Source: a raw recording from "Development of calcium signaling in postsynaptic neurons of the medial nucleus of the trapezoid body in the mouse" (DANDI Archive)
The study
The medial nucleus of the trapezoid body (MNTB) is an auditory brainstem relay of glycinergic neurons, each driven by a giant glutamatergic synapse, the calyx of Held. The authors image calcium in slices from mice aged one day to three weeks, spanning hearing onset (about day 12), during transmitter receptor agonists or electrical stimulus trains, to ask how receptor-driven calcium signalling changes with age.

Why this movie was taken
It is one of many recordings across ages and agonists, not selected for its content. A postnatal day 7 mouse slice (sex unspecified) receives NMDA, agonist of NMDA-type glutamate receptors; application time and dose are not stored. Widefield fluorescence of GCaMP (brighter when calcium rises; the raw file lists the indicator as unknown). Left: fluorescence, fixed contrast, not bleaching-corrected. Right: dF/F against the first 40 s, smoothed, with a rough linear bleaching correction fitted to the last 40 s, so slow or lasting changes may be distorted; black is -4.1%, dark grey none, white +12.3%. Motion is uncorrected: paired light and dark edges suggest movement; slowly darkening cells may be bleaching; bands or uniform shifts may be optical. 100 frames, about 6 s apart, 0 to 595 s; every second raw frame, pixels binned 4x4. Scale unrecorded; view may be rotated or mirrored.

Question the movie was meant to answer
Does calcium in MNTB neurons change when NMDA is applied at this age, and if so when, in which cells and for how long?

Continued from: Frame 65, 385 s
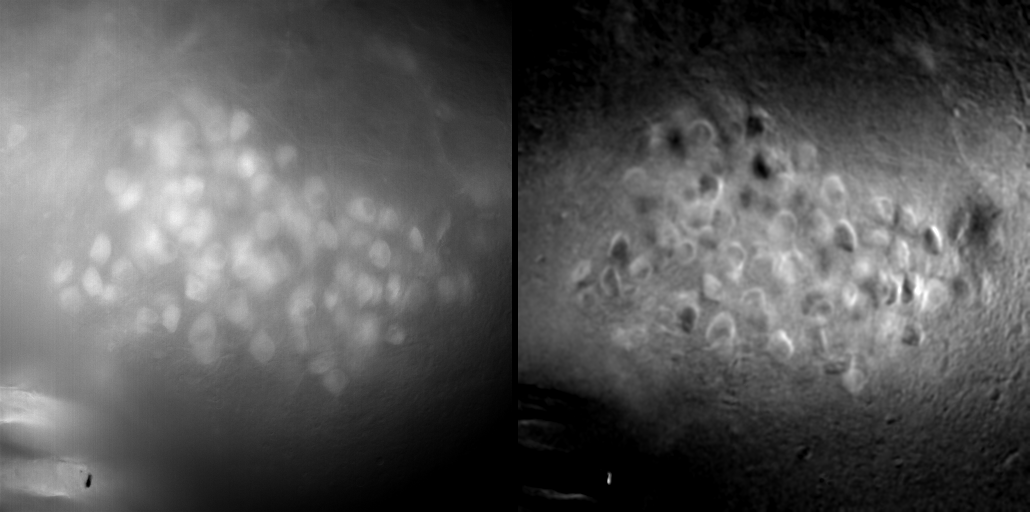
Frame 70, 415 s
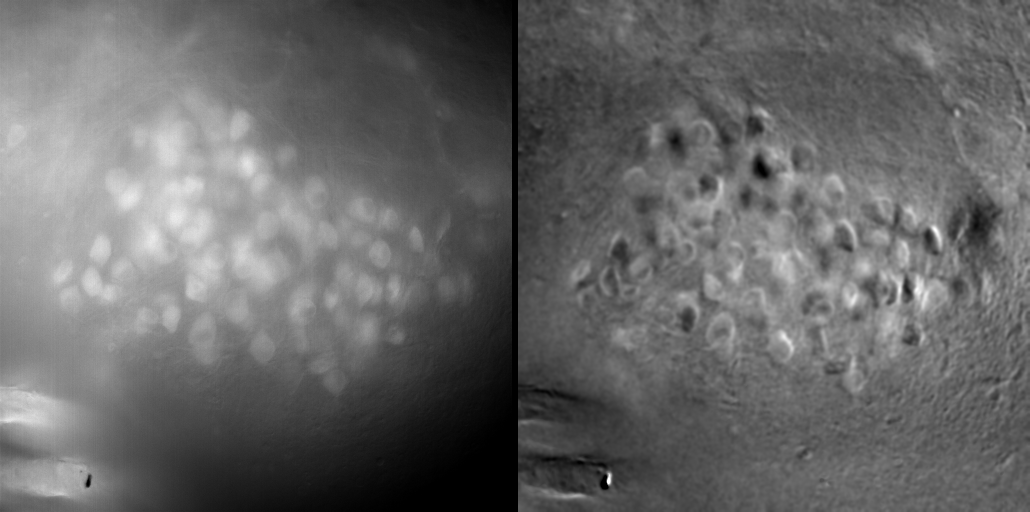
The MNTB neurons continue to lose calcium slowly, and no soma newly joins the response between 385 and 415 s. The clearest single-cell change is in a soma on the upper border, probably the isolated late responder. It goes from slightly brighter than its surroundings to darker inside, and also dims in raw fluorescence. Extrusion and mitochondrial uptake would explain its return towards rest, but sinking below its surroundings could also reflect bleaching or a focus shift, so I do not read it as a calcium undershoot.

A few central and upper somata dim similarly. The soma at the lowest tip weakens but stays visible, and several on the early-responding flank remain elevated, suggesting slow clearance or some continuing receptor-driven entry. Much of the nucleus's apparent loss of prominence comes from the surrounding tissue recovering abruptly at 391 s, which is optical. The paired edges barely change from then on, so tissue movement has slowed, and the rimmed dark somata still show no rise.

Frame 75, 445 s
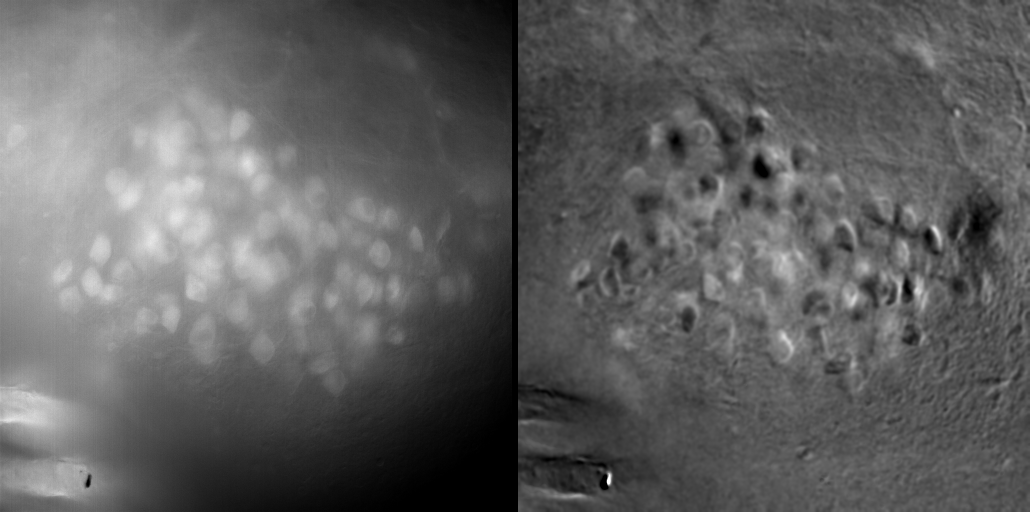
The MNTB neurons keep returning toward rest, with no soma newly joining and none re-firing the abrupt rises seen at 200 to 250 s. The soma at the lowest tip, still a filled cell body at 415 s, fades step by step until only a faint outline separates it from its surroundings. A ring-like soma on the lower border, one on the upper border and a round soma toward the outer end of the early-responding flank dim in the same gradual way.

Paired edges hardly change while these cells fade, so movement explains less of this loss than before. The decline probably reflects extrusion and mitochondrial uptake outpacing a shrinking NMDA receptor-driven entry, though bleaching could add to it. A central group and a few somata on the early-responding flank remain elevated, more than four minutes after onset, suggesting slower clearance or residual entry there. The rimmed dark somata still show no rise.

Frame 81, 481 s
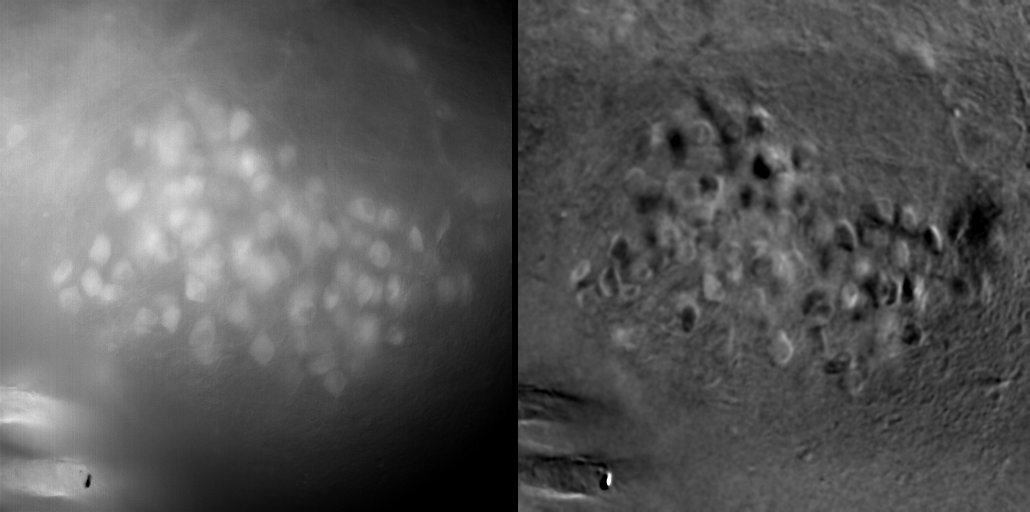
The MNTB neurons that held calcium longest are now giving it up too, and no soma newly joins or rises abruptly between 445 and 481 s. The central group, the main residue at 445 s, dims gradually. One of its somata turns darker inside than its surroundings from about 463 s, leaving a rim beside a still-bright neighbour. The ring-like soma on the lower border also keeps fading.

The gradual loss fits extrusion and mitochondrial uptake still outpacing whatever entry remains, about five minutes after onset. The cells below their surroundings need not be under resting calcium, since bleaching or slight focus drift could pull them down. The correction is set by the end of the recording, so differences between neighbours are safer evidence than how close the whole nucleus is to zero.

A few somata on the early-responding flank stay elevated, though their paired edges make the amount uncertain. The sudden darkening above and below the nucleus at 451 s reverses by the next frame and is optical. The rimmed dark somata remain unresponsive.

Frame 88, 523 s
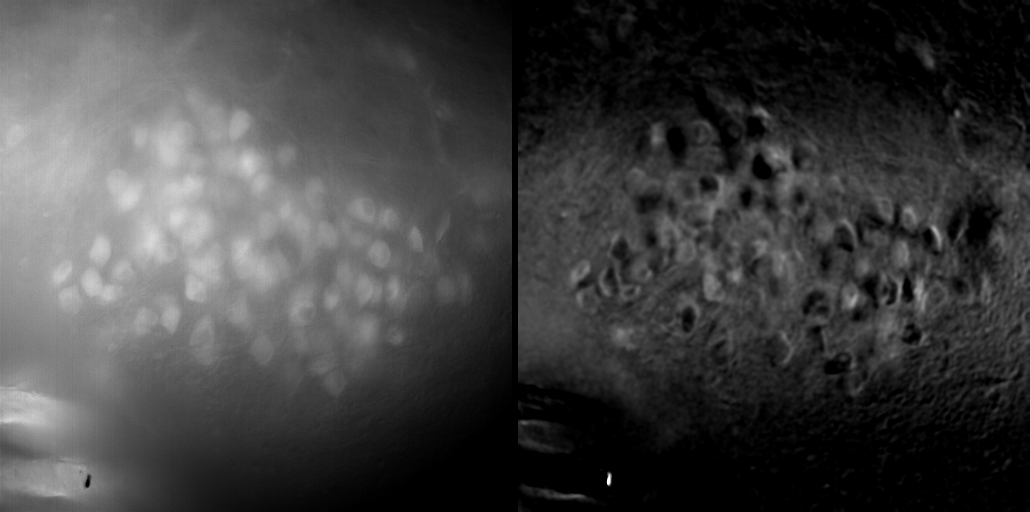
The MNTB neurons are in the last part of a slow recovery, with no soma newly recruited and no abrupt rise between 481 and 523 s. The ring-like soma on the lower border loses its remaining interior signal by about 505 s, leaving a one-sided crescent more typical of displacement than of raised calcium. The central group also keeps fading into the surrounding tissue, mostly before 511 s, although one filled soma on its fibrous side stays distinct.

Because the paired edges elsewhere hardly change, these losses probably reflect calcium extrusion and mitochondrial uptake still exceeding a small residual entry, with some contribution from bleaching. A few somata on the early-responding flank remain brighter than their neighbours, so clearance or residual entry probably differs between cells, but their edges keep this uncertain.

The abrupt darkening at 523 s also covers cell-free tissue and the pipette-like structure, so it is optical, not a collective calcium fall. The rimmed dark somata remain unresponsive.

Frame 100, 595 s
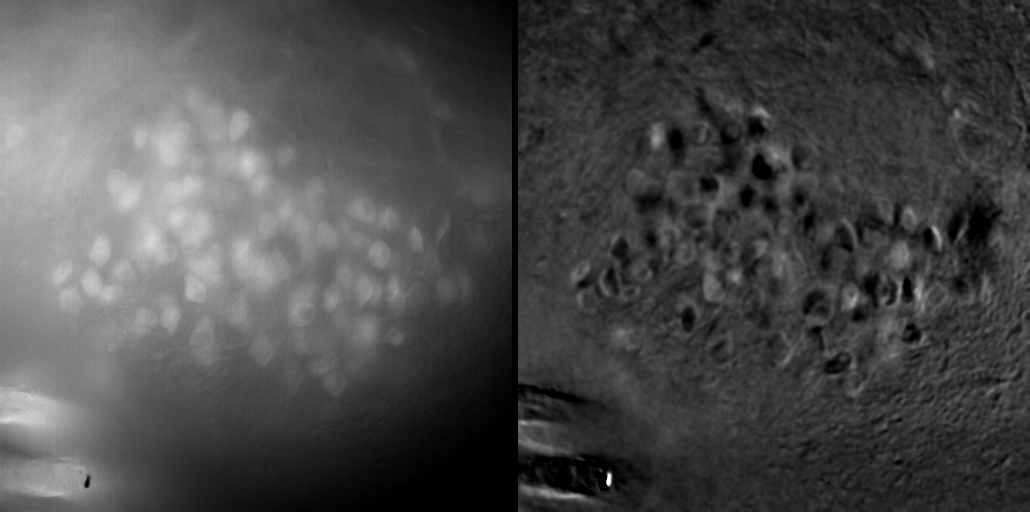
The MNTB neurons have nearly stopped changing: no soma is abruptly recruited between 523 and 595 s, and most keep the same contrast with their neighbours. One round soma on the early-responding flank becomes gradually more distinct throughout this period, gaining about 1% over its surroundings. Its raw fluorescence also grows relative to them, so this could be a small late calcium gain or a focus change; it is far slower than the abrupt rises at 200 to 250 s. A bright spot on the upper fibrous side pairs with a dark edge and is more likely displacement.

The filled central soma and a few on that flank remain brighter than their neighbours. Slow clearance alone should have kept fading them, so the plateau favours residual entry balanced by extrusion, or a lasting focus or bleaching difference. The correction holds this period near zero, so full recovery cannot be claimed. The darkening at 583 s reverses by 595 s in cell-free tissue too, and is optical.

The rimmed dark somata never gained signal of their own: several bright ones faded smoothly from the start, as bleaching would do, and the shared rise over them is explained by light from deeper cells. They are best called cells without a detectable response, since a small one could be lost in that light. Overall, many neurons rose from about 180 s, asynchronously, for tens of seconds to several minutes, and some more than once, consistent with NMDA receptor activation.

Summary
MNTB principal neurons are glycinergic relay cells that each receive a calyx of Held. NMDA can drive calcium into them directly, but magnesium block limits entry until they depolarise.

For about 170 s the neurons showed no sustained or widespread calcium rise. From 174 to 186 s the tissue above the nucleus and on its fibrous flank brightened first, and a subset of somata followed, most clearly on the opposite flank. Recruitment continued cell by cell to about 250 s, with individual somata often rising within 6 to 12 s, while a diffuse rise advanced across the nucleus from the fibrous flank to the opposite one over about 50 s. The nucleus's average peaked near 258 s, about 9% above its earlier level. Several neurons rose twice, one of them as late as 288 s.

From then on most neurons lost calcium gradually, with little change after 523 s. Extrusion and mitochondrial uptake probably came to exceed entry, as receptors inactivated or NMDA fell. A few somata stayed brighter than their neighbours, but tissue movement, which left crescent-shaped edges, and bleaching correction make full recovery uncertain.

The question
The movie answers this largely, but not the drug timing. Calcium rises in many MNTB neurons at this age: compare the quiet nucleus at 0 s with the first somata at 186 s and the widespread filled cell bodies at 246 s. Roughly half of the somata that can be followed rise above their surroundings, in all parts of the nucleus. Most stand out for about half a minute to two and a half minutes, whereas the whole-nucleus signal, which includes deeper cells, falls to half only near 440 s. A minority show no detectable gain of their own, although light from deeper cells could hide a small one.

The link to NMDA is inferred, because application time, dose and an antagonist are missing. It is supported by comparison: two other NMDA recordings labelled day 7 (one of uncertain drug and age) also rise, starting at a broadly similar time, whereas a day-21 NMDA recording shows no comparable rise. These are single recordings. Latency cannot be measured, and response size and the end state at 595 s remain uncertain.

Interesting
First, neighbouring neurons rise abruptly at different times, and several fade and rise again, most clearly the isolated upper-border soma (about 200 to 220 s, then 282 to 313 s). Each cell may cross its own depolarisation threshold for magnesium unblock, or spiking may add calcium entry. I am confident of the asynchrony and fairly confident of the repeat rises, though not of how far calcium fell between them. In an AMPA recording from the same mouse the whole field rises together within a frame or two, so staggering may be a feature of NMDA, but delivery could differ. Faster imaging with patch recording, low magnesium, tetrodotoxin or calcium-channel blockers would test this.

Second, the diffuse rise starts on the fibrous side and reaches the opposite flank last, yet somata on that far flank are among the first to respond. The sweep could be uneven drug delivery or spreading activity. The early somata could reflect a receptor or excitability gradient, perhaps along the tonotopic axis. Confidence is high for both patterns and low for their causes. Oriented slices, a tracer dye and reversed flow would separate these.

Third, several somata stay dark beside responders. They may be damaged or have fewer active NMDA receptors. Their smooth fading from the start fits bleaching without a response, and the small tissue shift is unlikely to hide a large one. Confidence is moderate that they did not respond strongly and low for the cause. Motion-corrected volumetric imaging, a calcium-insensitive reference and a final high-potassium challenge would help.

